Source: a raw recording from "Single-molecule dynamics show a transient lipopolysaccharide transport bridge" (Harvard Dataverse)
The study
The authors film single dye-labelled subunits (LptA, B, C, D or E) of the machine that carries LPS from the inner to the outer membrane of bacteria (inferred to be live Escherichia coli). Fast movies are used for tracking and slower ones for spot lifetimes; other recordings in the collection include arabinose induction of LptC variants or LpxC inhibition.

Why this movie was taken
It is one of several lifetime recordings of labelled LptC, the inner-membrane-anchored subunit, in untreated cells, made so that many spots could be pooled. No stimulus is recorded. Grey is LptC fluorescence; the tag and exact dye are unknown, and cell outlines are not shown. TIRF lights only the side of each cell next to the coverslip. Single panel, 150 frames 0.50 s apart (0 to 74.8 s), the start of a 200 s recording; exposure unknown. The view is a spot-rich 30.7 µm square at 0.080 µm per pixel, lightly smoothed, static background subtracted, fixed contrast, with no bleach or drift correction. Spots are diffraction-limited and can also vanish by bleaching, blinking or leaving the lit zone; some may be dye stuck to the glass. Brightness and counts are not comparable between movies.

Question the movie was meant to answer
How long do individual LptC spots stay visible at one place in untreated cells, and how do they behave over time?

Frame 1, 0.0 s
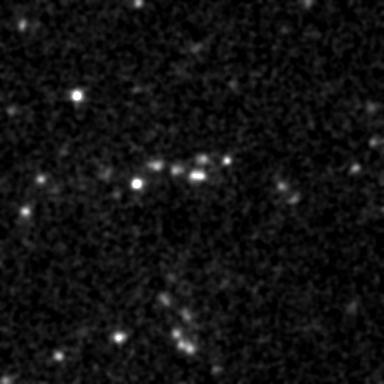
LptC is a small inner-membrane protein with one transmembrane helix and a periplasmic domain. Structural and biochemical work shows that it docks on the ATP-driven LptB2FG extractor and passes LPS to periplasmic LptA, which leads on to the LptDE translocon in the outer membrane [PMC6744409]. In the accepted model, ATP hydrolysis pushes each LPS molecule along behind the last, through a bridge between the two membranes [PMC8727689]. LptC in a complete bridge should be held nearly still, whereas free LptC, or LptC on an unbridged LptB2FG, should diffuse in the inner membrane. A one-helix test protein in E. coli diffuses at about 0.4 µm²/s [PMC4276291], or nearly 1 µm in half a second, so free LptC should blur or be lost between frames. How long spots persist in place therefore probes how stable the bridges are, with dye bleaching capping what can be measured.

At the start, these untreated cells show roughly two dozen labelled LptC spots, sparse enough that most are resolved. Several line up in a row about 7 µm long and in a shorter chain below it, probably along one or more unseen rod-shaped cells. Compact, round spots suggest LptC confined during the exposure. Faint, smeared ones could be moving or lie deeper in the evanescent field, and the elongated bright one is probably two neighbouring molecules. The brightest isolated spots could be several LptC copies or dye on glass. One frame cannot show binding or duration.

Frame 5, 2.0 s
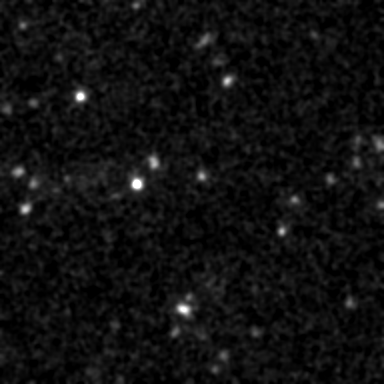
LptC is turning over at two speeds within two seconds: some molecules hold their place while others wander or vanish. The brightest spot in the row does not move, and LptC at its right-hand end stays put until 1.5 s but is gone at 2.0 s. The elongated bright spot beside it shrinks to a compact one by about 1 s, supporting two neighbouring molecules of which one bleached, blinked, unbound or moved off.

Elsewhere, a bright LptC spot left of the lower chain creeps roughly 1 µm in 1.5 s, then fades almost to background. I suggested that free LptC would blur or be lost, but this shows some mobile molecules can be followed. It could be free LptC, or LptC riding in an unbridged LptB2FGC complex. The bright isolated spot at upper left also steps about 0.3 µm, arguing against dye firmly stuck to glass, though the cell could have shifted. The lower chain rearranges almost every frame, too crowded to link identities safely.

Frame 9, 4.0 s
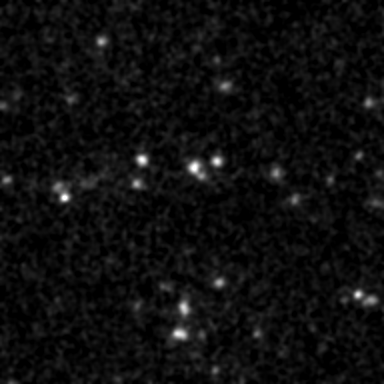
LptC keeps splitting into held and mobile molecules, and one held spot now changes abruptly. The brightest spot in the row is steady through 3.5 s, then drops within one frame to a fraction of its intensity at the same place. Such a step suggests more than one labelled LptC had shared the spot and at least one bleached, blinked or left; a partial-exposure blink is possible too.

Its neighbour drifts about 0.9 µm toward the left, smeared while moving, and becomes compact at 4.0 s, as if slowed, though one frame cannot show docking. Dimmer LptC to the right of the row and beside the lower chain stays within localisation error for all 2 s, as LptC in a bridged complex would, or dye stuck to the glass. LptC also appears beside the right-hand row spot and near the left end of the row, by diffusion into the lit zone, binding or dye recovery. The isolated upper-left spot smears and fades, further evidence against stuck dye there.

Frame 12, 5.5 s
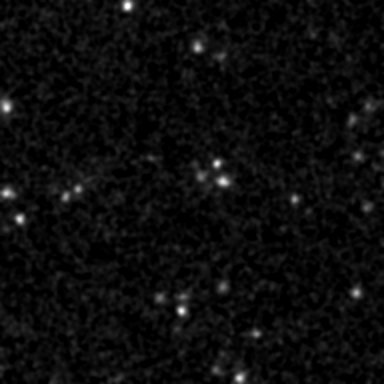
LptC is being lost from some places and held at others, while one molecule shows a possible shift from mobile to held. Two compact LptC spots in the left half of the row vanish within one frame after 4.0 s, and a bright one near the centre collapses to a dim smear. Compactness in a single frame is therefore not evidence of docking, although bleaching or blinking could also end these signals.

At the left end of the row, LptC is a diffuse haze through 4.5 s, then a compact spot that keeps its place at 5.0 and 5.5 s. That is what capture by a complex would look like, but replacement by another molecule is possible. LptC also appears at 5.0 s below the held spot at the row's centre and remains nearby.

Three dimmer LptC have now held much longer. The one right of the row has occupied its place since the start, the one just below the row since about 1 s, and the one beside the lower chain since about 1.5 s. Dwells of 4 to 5.5 s are far longer than a freely diffusing LptC could stay within one spot, so these are anchored to something, either a bridge or the glass.

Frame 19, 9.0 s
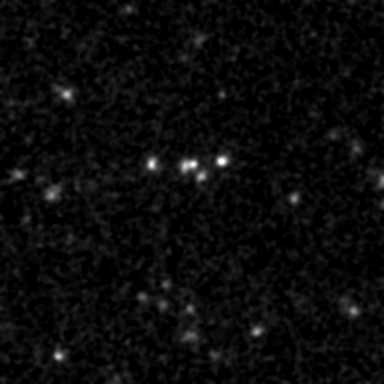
LptC continues as a mixture of long-held and fast-exchanging molecules, and the held ones now separate clearly from the rest. LptC right of the row has kept its place for all 9 s, LptC just below the row for about 8 s and LptC beside the lower chain for about 7.5 s. That fits LptC in bridged complexes, though dye on glass would also stay put.

LptC appears below and left of the lower chain at 6.0 s and is still in place at 9.0 s. It sits within about 0.04 µm of a spot seen there from 0.0 to 1.0 s, so this is a return to one exact place. An empty complex refilled by another LptC could do that, but so could one dye going dark and recovering.

By contrast, the LptC that arrived below the row's centre at 5.0 s dims and is gone by 6.5 s. The held one above it smears at 7.0 s, and at 7.5 s a much brighter compact spot sits about 0.45 µm away, at the row's right end, and stays there through 9.0 s. The jump in brightness favours a second arrival over a simple hop. The lower chain keeps reshuffling, so its LptC is mostly mobile.

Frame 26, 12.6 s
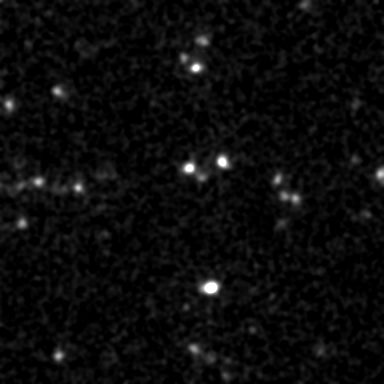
LptC can arrest for seconds even where most of it is mobile. In the lower chain, one molecule is compact by 11.0 s and barely moves through 12.6 s, as expected after docking. A neighbour about 1.5 µm away becomes a smear leading up to it, then merges as the spot broadens and brightens, so two or more labelled LptC probably now lie within one diffraction limit. They need not share a complex: structures show one LptC per LptB2FGC.

The long dwells now diverge. LptC right of the row has held its place for 12.5 s, while another LptC roams within about 1.5 µm of it. LptC just below the row has stayed nearly 12 s, the lower-left one 6.5 s and the bright one at the row's right end 5 s. A new bright LptC near the top, arriving at 11.5 s, is fixed by 12.0 s. LptC beside the lower chain instead drops sharply at 9.5 s and is lost by 11.0 s; bleaching or release could explain this.

In the left half of the row, one LptC fades out by 11.5 s. The central one is missing at 11.0 and 11.5 s, then LptC reappears about 0.6 µm away, more likely a new or moved molecule than a stationary blink.

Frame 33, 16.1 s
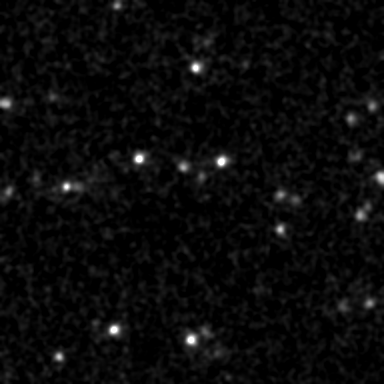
The arrested LptC in the lower chain did not last. Its merged spot shrinks to a compact one at 13.1 s, then at 13.6 s only a dim smear remains, which wanders until about 15.1 s. Two stepwise losses support at least two labelled LptC. The smear would fit one being released after only about 2 s, although bleaching plus another mobile molecule would look the same. By 16.1 s the chain is empty.

Below it, LptC appears at 13.6 s and keeps its place to 15.6 s. A second joins about 1 µm away and outlasts it, so seconds-long pauses recur at separate sites.

The long dwells lengthen: LptC right of the row reaches 16 s, LptC just below the row about 15 s, the lower-left one 10 s, the row's right-end one 8.5 s and the one near the top 4 s. Only the one just below the row sits among wandering LptC, which makes a complex in a cell the better reading there; for the others stuck dye is at least as likely. Far left, LptC holds one place for at least 5 s, to 15.6 s, then a bright spot lies 0.9 µm away beside a dim remnant. That remnant favours a second arrival over a simple hop.

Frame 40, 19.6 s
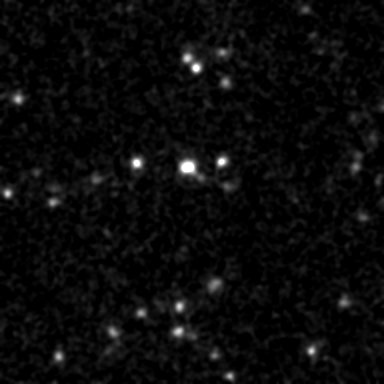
LptC exchange outpaces most of the long dwells here. Two bright molecules below the lower chain vanish within one frame after 16.1 s. The emptied chain shows three LptC at 16.6 s and more at 17.1 s, then only faint signal and one dim spot by 18.1 s, so most of its labelled LptC is not anchored for long. At its right end, LptC occupies nearly the same place at 16.6 to 17.1 s and again at 18.1 to 19.1 s: one molecule that moves or blinks, or repeated capture at one complex.

Near the centre, LptC is intermittent, smears at 19.1 s, then becomes the brightest spot at 19.6 s. Two or more labelled copies probably overlap.

Right of the row, the molecule in place since the start dims over about 2 s and is gone by 18.1 s, a dwell of about 17.5 s ended by release, bleaching or dye instability. The lower-left LptC has held for about 13.5 s and the right-end one for 12 s. Another stays fixed near the top, just beside a lane where mobile LptC moves, so the two may or may not share a cell.

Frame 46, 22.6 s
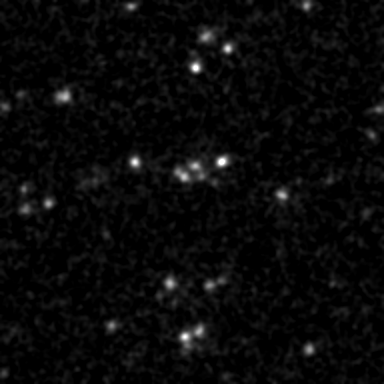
LptC that had converged near the centre of the row now comes apart. The very bright spot stays within a few tenths of a micrometre from 19.6 to 22.1 s, elongated at first, then is replaced within one frame by about three dimmer spots spread over 1 to 1.5 µm; a faint LptC to their right was already there. This supports overlapping labelled copies. Dispersal in the membrane fits best, although bleaching of a bright emitter could have unmasked neighbours.

The lower-left LptC disappears between 21.1 and 22.1 s, ending a dwell of about 15 s. No other LptC has come within about 1 µm of it, so it probably lay outside the cells as stuck dye, and this loss is better read as bleaching than release.

Right of the row, LptC is back at the site emptied at 18.1 s, within about 0.1 µm, from 20.6 to 21.6 s, then gone: brief recapture or a blinking dye. In the lower chain, two neighbouring LptC pause for about 2 s, then both leave their places at 22.6 s. Another, about 1.4 µm away, brightens, so it is probably not one of them hopping. LptC near the top and at the row's right end stays fixed throughout.

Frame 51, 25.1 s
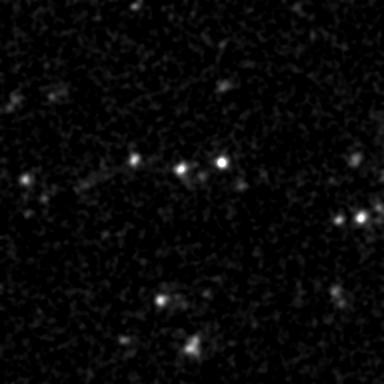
A fixed LptC signal ends abruptly at one site here and survives at another. The molecule near the top holds its place from 12.0 to 24.1 s, about 12 s, and is gone in one step by 24.6 s. Another labelled LptC comes within about 1 µm at 23.1 to 23.6 s without shifting it, so crowding alone did not displace it. Release or bleaching could explain the loss. Its upper neighbour disappears by 25.1 s, while a dim LptC appears about 3 µm away, too far to link safely.

LptC at the row's right end stays within localisation error throughout, for about 17.5 s so far, although mobile LptC gathers nearby and disperses.

Elsewhere, stops are brief. A central LptC holds at 23.6 to 24.1 s, smears, then is compact about 0.7 µm away, as if released and recaptured. A lower-chain LptC pauses from 23.1 to 24.1 s, vanishes for one frame, and LptC reappears 0.9 µm away. Free diffusion alone covers nearly 1 µm per frame, so either could be one molecule pausing twice. A displaced return argues against a stationary blink, though replacement by another molecule remains possible.

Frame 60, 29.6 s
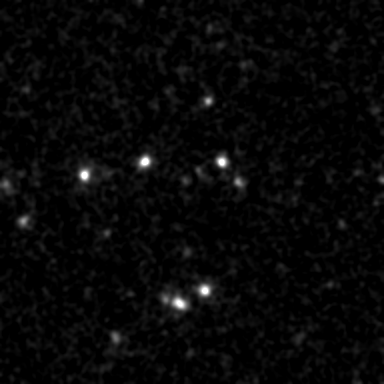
LptC keeps returning to particular places between spells of movement, as repeated capture at long-lived complexes would produce. At the row's left end, a haze of mobile LptC condenses into a bright compact spot at 27.1 s, spreads again by 28.1 s, then is compact at 29.6 s within about 0.2 µm of the same place. Chance slowing of molecules confined to one cell could look similar.

The next LptC along the row fades by 27.1 s, is missing at 28.1 s and reappears within about 0.3 µm at 29.1 s, so blinking or recapture fits. The brighter spot 0.7 µm away at 29.6 s is a hop or another molecule.

LptC at the row's right end has not shifted, for about 22 s if it is one molecule. The lane used by wandering LptC lies about 1 µm from it, which makes stuck dye a serious alternative. In the lower chain, one position stays occupied within about 0.4 µm for most of 26.1 to 29.6 s while neighbours come and go, so even there some LptC may be anchored for seconds. The bright LptC far right fades and is gone by 28.1 s, through release or bleaching.

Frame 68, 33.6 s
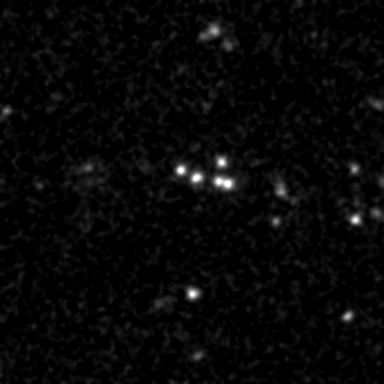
LptC capture at recurring sites continues while the pool around them turns over. The molecule at the row's right end stays within localisation error through 33.6 s, so its dwell is about 26 s if it is one molecule, from LptC in a very stable bridge or from dye on the glass. The next bright LptC to its left is lost between 30.6 and 31.1 s, yet LptC is back within about 0.3 µm at 33.1 s and gone again at 33.6 s. Repeated capture or blinking fits. The left-end molecule, compact at 29.6 s, becomes a haze by 30.1 s and stays diffuse, as if released.

In the lower chain, LptC occupies one place from 31.1 to 33.1 s, varying in brightness, before only a faint smear remains. Far right, another holds from 31.1 s.

By 33.6 s, four compact LptC lie just below and left of the right-end molecule. At least two were near their places at 33.1 s, so they are not all passing through. Gathering by chance in one cell is enough to explain this; the frames do not show a shared complex.

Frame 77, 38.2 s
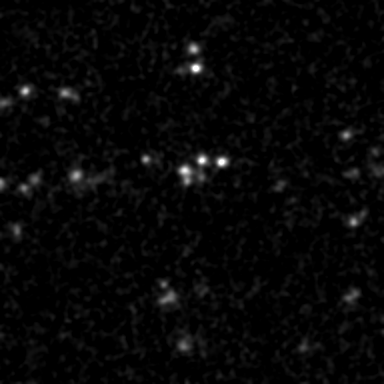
LptC returns here to an exact place near the top. It appears at 37.2 s and is fully bright at 37.7 and 38.2 s, within about 0.03 µm of the molecule lost at 24.6 s and equally bright. A chance arrival so precise is unlikely, so this is a complex refilled after 13 s or the same dye recovering from a dark state.

LptC at the row's right end stays bright and within localisation error, for about 31 s if it is one molecule; a very stable bridge would allow this, and so would stuck dye. Of the four LptC gathered beside it, the left two lose their compact spots by 34.1 s, though LptC stops there again at 34.6 s. The lower-right position stays occupied within about 0.5 µm until 37.1 s and is empty by 38.2 s. Such separate losses support chance gathering rather than one assembly. Just below the row, LptC again holds the place kept at the start, from about 35.1 s.

Farther left, LptC appears at 34.1 s and dims sharply between 35.1 and 36.1 s, with loss of one of two labelled copies or replacement. A lower-chain LptC pauses until 35.1 s, then LptC sits about 0.8 µm away from 36.1 to 37.1 s.

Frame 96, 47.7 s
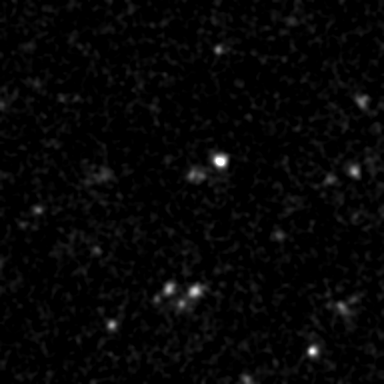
One fixed LptC signal persists while almost everything around it turns over. The molecule at the row's right end keeps its place in every frame, a dwell of about 40 s if it is one molecule. It brightens and broadens slightly at 47.7 s, so a second labelled LptC may lie close by. A stable bridge could explain this, but so unusual a dwell, about 1 µm from the lane of wandering LptC, points at least as strongly to stuck dye. The LptC that returned near the top is gone by 40.2 s, after about 2 s, and the one just below the row is gone by 40.7 s, after about 5 s.

LptC at the row's left end gives the better evidence for recapture, because mobile LptC surrounds it. It is compact at 38.2 s, a mobile haze at 39.7 to 41.2 s, compact again within about 0.3 µm at most times from 43.2 to 46.2 s, then haze at 47.7 s. A vacant complex catching LptC from the surrounding pool would behave this way. Near the left edge, LptC likewise disappears by 43.2 s and is back in place at 44.7 s, although blinking could mimic that.

The group beside the right-end molecule thins after 39.7 s to one or two LptC that still stop briefly, as at 41.2 and 45.2 s. Lower-chain LptC mostly reshuffles; one pauses at 43.2 to 44.7 s.

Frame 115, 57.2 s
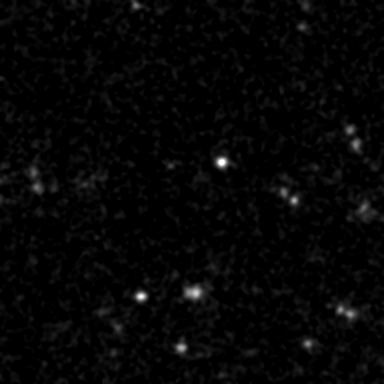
LptC's right-end signal outlasts another cycle of exchange: it keeps its place in every frame, for about 50 s if it is one molecule. Its extra brightness at 47.7 s is gone by 48.7 s, as if a second labelled copy passed by. Such a dwell could come from a very stable bridge, but stuck dye is increasingly plausible.

Beside it, the smear gives way to two LptC by 48.7 s. The left one stays within about 0.5 µm until 54.2 s, and LptC is there again at 56.2 to 56.7 s. The other shifts about 1 µm, then stays within about 0.6 µm from 53.7 to 56.2 s. Both sites are empty by 57.2 s, so these stops last only seconds.

LptC right of the row returns to within about 0.1 µm of its old place at 49.7 to 50.7 s, is absent from 51.7 to 52.7 s, and remains from 53.2 s; recapture or blinking fits. By contrast, LptC at the row's left end condenses at 50.7 s and again at 54.2 s about 1.6 µm apart, weakening the case there for a single capture site.

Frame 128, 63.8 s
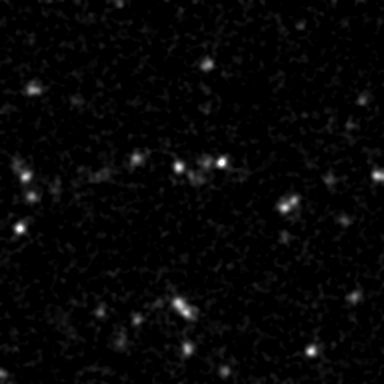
LptC keeps part of its labelled pool while individual molecules exchange. Spots are more numerous than at 57.2 s, yet over the first minute their average number has fallen by about a quarter, so unbleached LptC diffusing in, or dye recovery, replaces most but not all of the losses to bleaching.

LptC at the row's right end still has not shifted, for about 56 s if it is one molecule, with stuck dye unresolved. LptC right of the row stays in place throughout, dimming at 61.7 s, for about 10.5 s since 53.2 s. Its first partner is gone by 58.2 s, and another LptC appears on its other side at 62.8 s.

Below these, one LptC holds from 57.2 to 62.8 s, then a brighter spot lies about 0.6 µm away: a hop or a replacement.

At the row's left end, LptC is compact at 61.7 to 62.8 s while haze persists beside it. Mobile and arrested molecules can therefore coexist there, so earlier "condensing" haze need not have been one molecule stopping.

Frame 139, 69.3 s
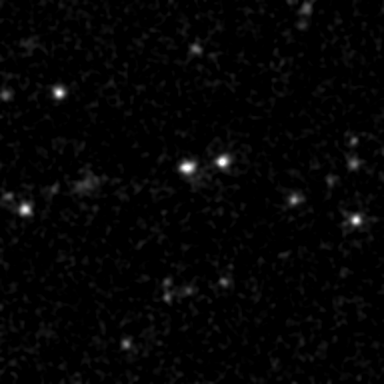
LptC is held at only a few sites, while the mobile pool turns over within about a second. The molecule at the row's right end has not shifted, for about 62 s if it is one molecule. At 64.8 s its spot widens toward the left as its neighbour leaves its place. It is brighter from 65.3 to 66.3 s and from 67.3 to 68.3 s, but back to its usual level at 66.8 s, so a second labelled copy probably overlaps it twice. LptC is back within about 0.2 µm of the neighbour's old position at 68.8 s and 0.7 µm from it at 69.3 s, as a return or replacement.

Right of the row, one of the pair is lost by 64.8 s and the other stays in place, separate losses that suggest they were held independently.

At the row's left end, two compact LptC appear at 67.3 s, a bright elongated spot lies near the dimmer one at 68.3 s, and only haze remains at 69.3 s. Such brief stops argue against lasting capture.

Lower-chain LptC stays within about 0.6 µm until 65.8 s; several others visible at 67.3 s are nearly all gone by 68.3 s. Fewer spots remain now; fluctuation and gradual bleaching can both contribute.

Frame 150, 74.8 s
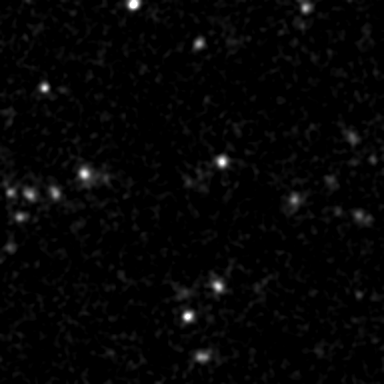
LptC ends the movie as it began, with a few fixed spots amid rapid exchange. The right-end signal keeps its place in every frame since 7.5 s, about 67 s if it is one molecule. The lane of wandering LptC has stayed about 1 µm away from it, so stuck dye is now at least as likely as a very stable bridge. LptC right of the row also stays put, for about 21.5 s since 53.2 s.

Beside the right-end molecule, LptC alternates between compact and smeared, stopping at places spread over about 0.8 µm before only haze remains. Stops so near each other yet displaced suggest brief arrests of mobile LptC.

At the row's left end, LptC is compact at 72.3 to 73.3 s, haze at 73.8 s, then compact within about 0.3 µm at 74.8 s, partly reviving the recapture idea. A lower-chain LptC holds from 70.3 to 72.8 s, then appears about 0.6 µm away.

Several spots arrive at the left edge, but the total is close to that at 69.3 s and about a third below the start, a slow net loss that bleaching explains. Observed dwells remain minimum attachment times.

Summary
LPS export is thought to need a bridge from LptB2FG through LptC and LptA to LptDE. Bridged LptC should stay still while unbridged LptC diffuses in the inner membrane. This movie shows mostly mobile LptC: it creeps, smears and vanishes along rod-shaped lanes that, added up over the movie, outline the cells. Within those lanes LptC often stops for one to a few seconds, and at a few places longer, as just below the row from about 1 to beyond 16 s. Signal near the row's centre at 19.6 to 22.1 s broke into several dimmer LptC at 22.6 s. The longest-held spots tell a different story. The one at the row's right end lasted from 7.5 to 74.8 s, the lower-left one from 6 to 21 s, the top one from 12 to 24.1 s, and the one right of the row for 17.5 s and again from 53.2 s. All lie beside or outside the lanes of mobile LptC, so dye on the glass is a likely source for them. The average number of spots fell by about a third.

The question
This movie answers it partly. When spots staying within about 0.2 µm are linked, about 95% end within 2 s, most of them after a single frame, and fewer than 2% outlast 4 s. Four of the five runs longer than 15 s lie where mobile LptC is almost never seen, against 3% of brief spots. A second untreated LptC recording gave the same contrast (80% against 3%), whereas long-held LptA was off its lanes in only about a third of cases. The longest dwells should therefore not be read as bridge lifetimes; stops of seconds inside the lanes are better candidates. Since a few stationary spots survive all 75 s, bleaching need not cause most short dwells. Movement, blinking, crowding and bleaching still prevent a true unbinding time; that needs cell outlines, pooled in-cell tracks and bleaching controls.

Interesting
First, signal returns to exact sites: near the top after 13 s (within 0.03 µm, equally bright), at lower left after 5 s (0.04 µm), and right of the row three times (about 0.1 µm). Refilled complexes could do this, but off-lane positions favour one stuck dye going dark and recovering. Just below the row, inside a lane, a place held at the start is filled again from about 35 to 40 s and is the better case for recapture. Confidence in recapture is low to moderate; label LptC and LptD in two colours, with cell outlines.

Second, LptC often pauses for seconds, then appears 0.6 to 0.9 µm away, about the distance a free one-helix protein covers in one frame (0.4 µm²/s in E. coli [PMC4276291]). This could be repeated short-lived bridging, or different molecules. Confidence is low to moderate; track faster and compare LptC unable to bind LptA.

Third, labelled LptC copies sometimes overlap and separate (12.6 to 13.6 s, 22.6 s). This could reflect clustered bridges, but chance crowding is likelier. Confidence in clustering is low; test with sparser labelling and two-colour LptC.

